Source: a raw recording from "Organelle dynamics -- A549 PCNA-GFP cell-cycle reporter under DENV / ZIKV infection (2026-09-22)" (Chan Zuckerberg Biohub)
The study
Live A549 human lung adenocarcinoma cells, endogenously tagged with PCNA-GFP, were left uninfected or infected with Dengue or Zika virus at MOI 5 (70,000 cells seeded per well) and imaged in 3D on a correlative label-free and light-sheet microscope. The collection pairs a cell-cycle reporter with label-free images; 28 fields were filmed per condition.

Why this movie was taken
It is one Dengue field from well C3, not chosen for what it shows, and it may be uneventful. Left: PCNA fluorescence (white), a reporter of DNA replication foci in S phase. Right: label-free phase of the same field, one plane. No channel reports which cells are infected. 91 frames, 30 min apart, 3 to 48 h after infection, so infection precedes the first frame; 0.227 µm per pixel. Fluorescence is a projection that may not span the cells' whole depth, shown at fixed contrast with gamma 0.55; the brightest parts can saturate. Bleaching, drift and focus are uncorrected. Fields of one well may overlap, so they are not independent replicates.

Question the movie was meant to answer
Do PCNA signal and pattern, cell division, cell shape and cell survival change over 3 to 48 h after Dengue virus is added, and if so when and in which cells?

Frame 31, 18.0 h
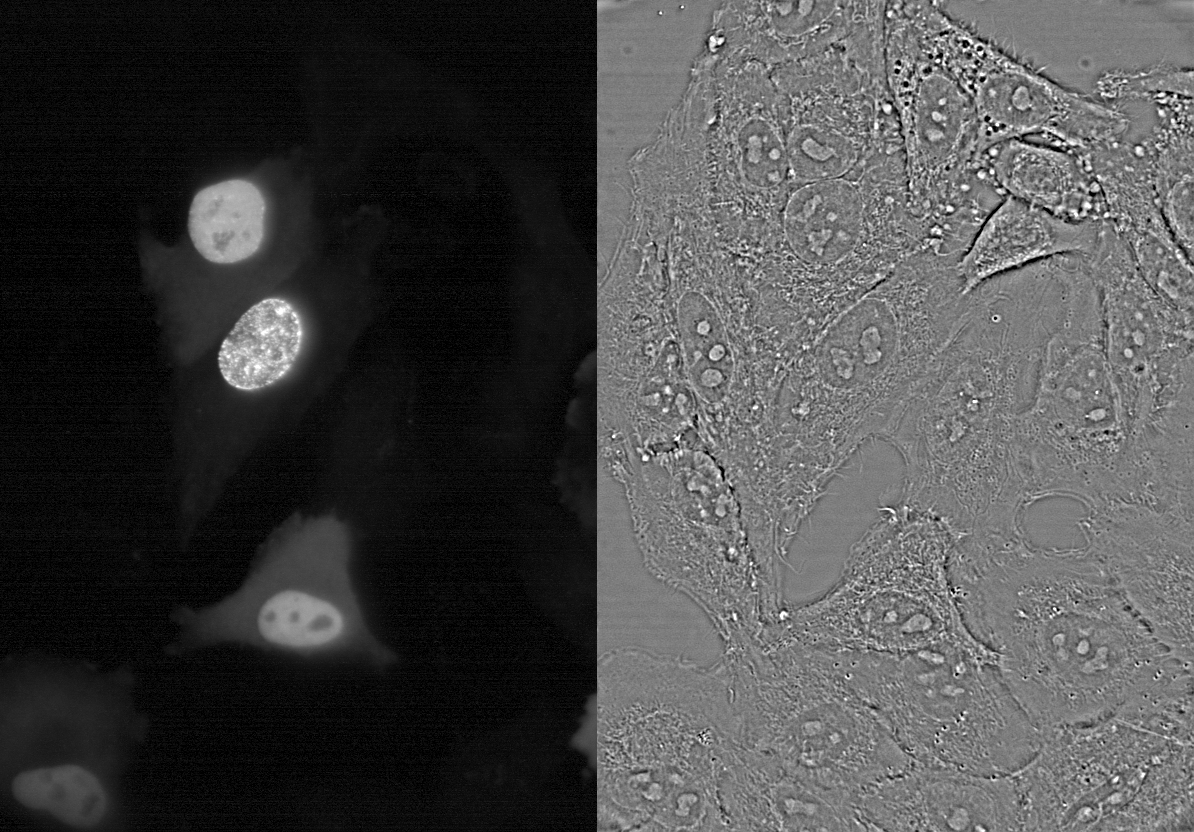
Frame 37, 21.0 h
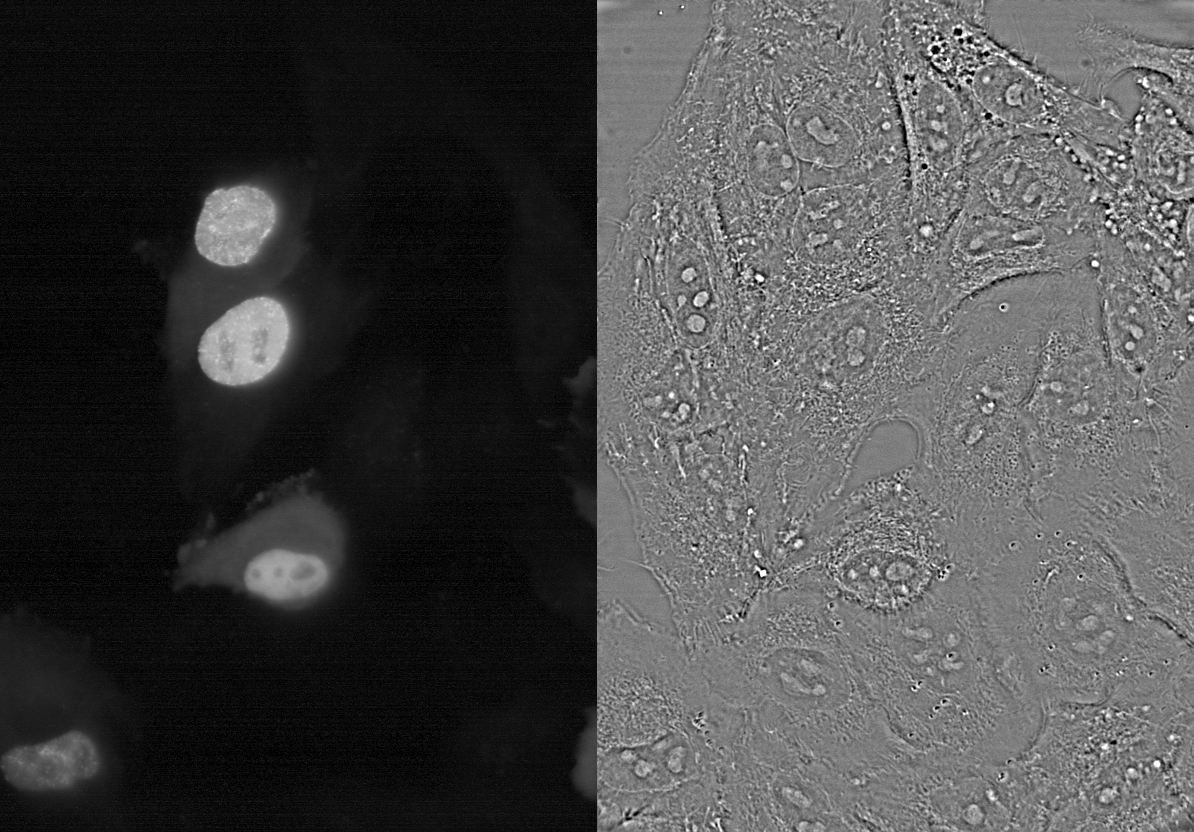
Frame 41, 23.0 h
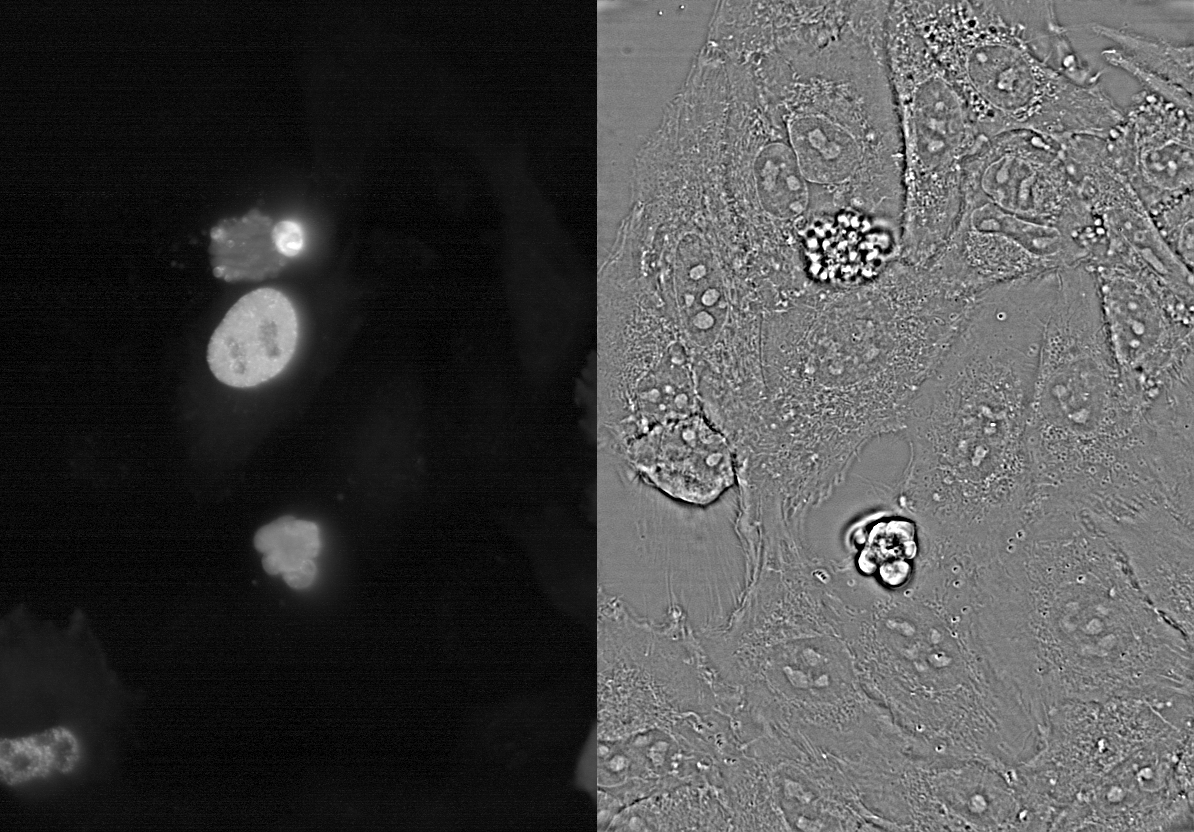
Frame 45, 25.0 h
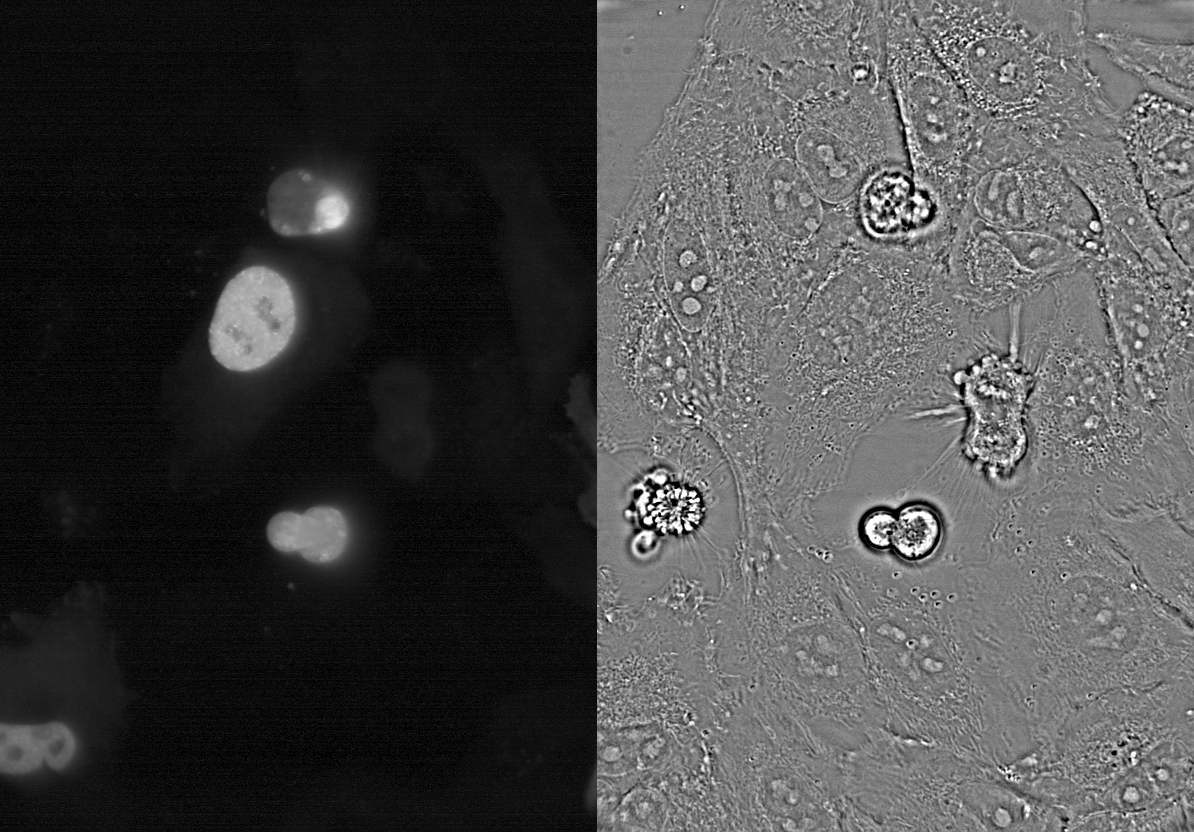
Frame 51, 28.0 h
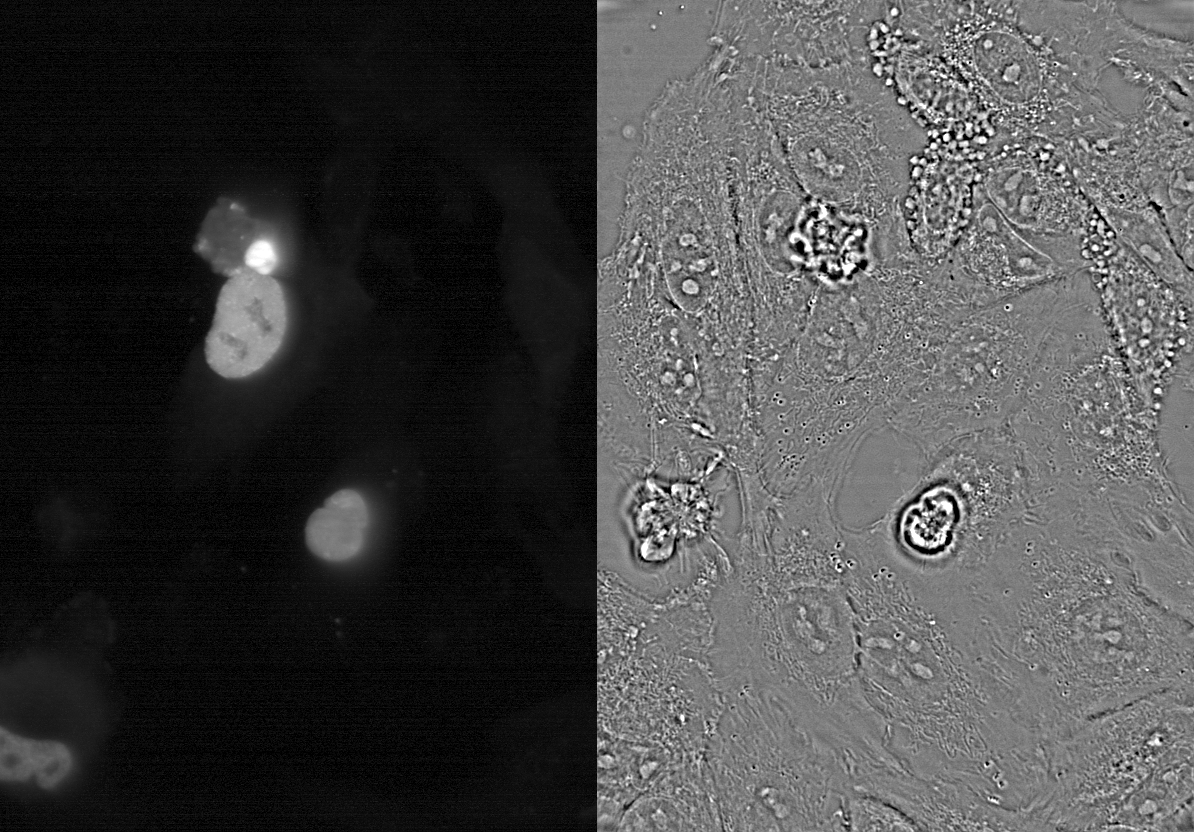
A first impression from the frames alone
Four separated cells change state around 20.5-23.5 h, including two deaths in one 30 min step. Seen: the upper nucleus turns mottled at 20.5-21.0 h, the lower-edge nucleus gains foci at 21.0 h, and the lone cell retracts by 21.0 h. The upper and lone cells both collapse at 21.5 h, and an unlabelled edge cell contracts by 23.0 h and blebs by 23.5 h. No clear death occurred in the preceding 18 h, and no new one was noted between 23.5 and 32.5 h. The two cells that died together do not touch and appear to be in different cycle stages (post-S and never seen in S). Inference: a shared trigger, such as a medium, temperature or light event, a diffusible signal, or a common infection clock, may have tipped primed cells. Coincidence among few cells remains possible.

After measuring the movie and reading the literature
Dengue-treated cells start dying around 20-23 hours
In 3 of 3 filmed areas of one Dengue-treated well, cell deaths were first seen 20 to 22 hours after infection and then continued, which fits a virus-set timetable but cannot be separated from a well effect, because only one well per condition was filmed and 1 of 2 uninfected areas also lost a cell at 22 hours.

What could not be tested comes first. One well was filmed per condition, infection is not labelled, death was scored by eye, and frames before 20 h and the controls were sampled rather than read one by one. Cause is therefore untested.

The first reader saw four cells in one Dengue field change at 20.5-23.5 h and suspected a shared trigger. The pixels bear out what was seen. The upper cell's nucleus turns finely granular at 20.5-21.0 h (texture 0.073 to 0.117) while its nucleolar shadows fade. The lone cell retracts with no nuclear change. Both bleb at 21.5 h, and an edge cell does so by 23.5 h. No focus jump or brightness step accompanies this, and the deaths are visible in the single-plane phase image, so the fluorescence projection did not create them. The fourth cell is different: its nucleus shows foci from 21.0 h like an ordinary start of S phase. So 3 of 4 cells die and 1 of 4 does not. Two of three deaths sharing a frame would happen 34% of the time by chance.

The timing repeats. In 3 of 3 Dengue fields the first deaths seen fall at 20.0-22.0 h, nine in all by 23.5 h (3, 4 and 2), and deaths continue later. A change in rate near 20 h is well supported within this well: all 19 scored onsets up to 33 h come at or after 20 h (p about 2e-7, boundary chosen afterwards). A peak is not: 9 of 19 onsets in the first 8 of 27 frames gives p = 0.08, and the lull at 24-26 h arises somewhere in 27% of random draws.

The control evidence is mixed. One of two uninfected fields lost one cell, at 22.0 h, with the same appearance; no death was seen in the other. The Zika field had no death in the window, then one at 24.0 h and heavier loss from about 32 h. At field level these numbers are too few to prove that the virus is responsible.

The best reading, at about 65%, is that infection sets a clock and apoptosis-like death begins at about 20 h in this well. A well effect is the main rival. Whether cell-cycle stage matters cannot be told from two dead cells with known PCNA history.

No paper accompanies the record. The nearest opened paper images Zika-infected A549 cells live and finds that death follows infection cell by cell. Bulk Dengue work in A549 gives 7% death at 24 h and 20% at 48 h, and another study finds prominent death only at 48 h. What is new is modest: half-hour death times in one Dengue well. Blind scoring of all 28 fields per condition, with replicate wells, would decide.

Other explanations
1. Well effect unrelated to virus (density, medium, light dose): about 15%. Untestable with one well per condition; control fields look denser (not counted). Against: the Zika well also begins losing cells at 24.0 h, more heavily by about 32 h.
2. Instrument, light or medium event at 21-22 h: about 10%. For: 1 control death at 22.0 h. Against: no step; 0 deaths seen in control 0140 and 1 in control 0028 in the window; 0 of 1 Zika fields; Dengue deaths continue after it. Logs not seen.
3. Diffusible signal synchronising cells: about 5%. For: several 0056 deaths (21.5, 23.0, 26.5 h) lie in one part of the field; spatial clustering was not tested. All three fields lack deaths at 24-26 h (p = 0.02, chosen after seeing it, but a gap that long arises in 27% of draws). Against: first deaths differ by up to 2 h between fields; in the main movie the middle cell beside the dead upper cell persists to 48 h.
4. Chance with no change in rate: about 5%; disfavoured by a check, within one well.

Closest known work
Nearest: PMC5850402 (opened), live single-cell imaging of Zika in A549 at MOI 10; over 50% of infected cells die within 16 h of reporter translocation, uninfected cells mostly survive. Same: A549, death scored from label-free shape. Differs: Zika, infection reporter, no PCNA.
PMC7766445 (opened): Dengue in A549, cell death 6.78% at 24 h and 19.81% at 48 h. Same: virus and cell line. Differs: bulk endpoints.
PMC3817122 (opened): Dengue in A549, virus peaks at 24 h, death prominent at 48 h; later than here, so against an exact 20 h norm.
PMC9431523 (opened): Zika in A549, impedance begins to fall at about 24 h; population signal.
PMC9640912 (opened): Dengue in U2OS, reporter starts at about 8 h, half-maximum about 14 h; no death timing found.
PMC2045667 (opened): Dengue stress response in A549; no death times found.
What is left as new: half-hour Dengue death times in three fields of one well, with PCNA state for a few cells. One search for PCNA with Dengue death found nothing (abstracts only).

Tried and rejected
- Automated death counting from local phase contrast: catches the two 21.5 h deaths but also mitoses and granular cells, so onsets were hand-checked by one unblinded reader. A check's list was cut off in the Zika movie.
- Focus, drift or splice artefact: nothing in a check.
- Same-frame coincidence as evidence of a trigger: 34% by chance.
- Early wave then lull: p = 0.08 and 27%, not supported.
- S-phase re-entry of the upper nucleus: granules finer and weaker than S-phase foci; mitotic or pre-apoptotic condensation both fit, unresolved.
- Not opened: Dengue 0061 and 0106, control 0188 (limit of five). Overlap between fields was judged only by eye.

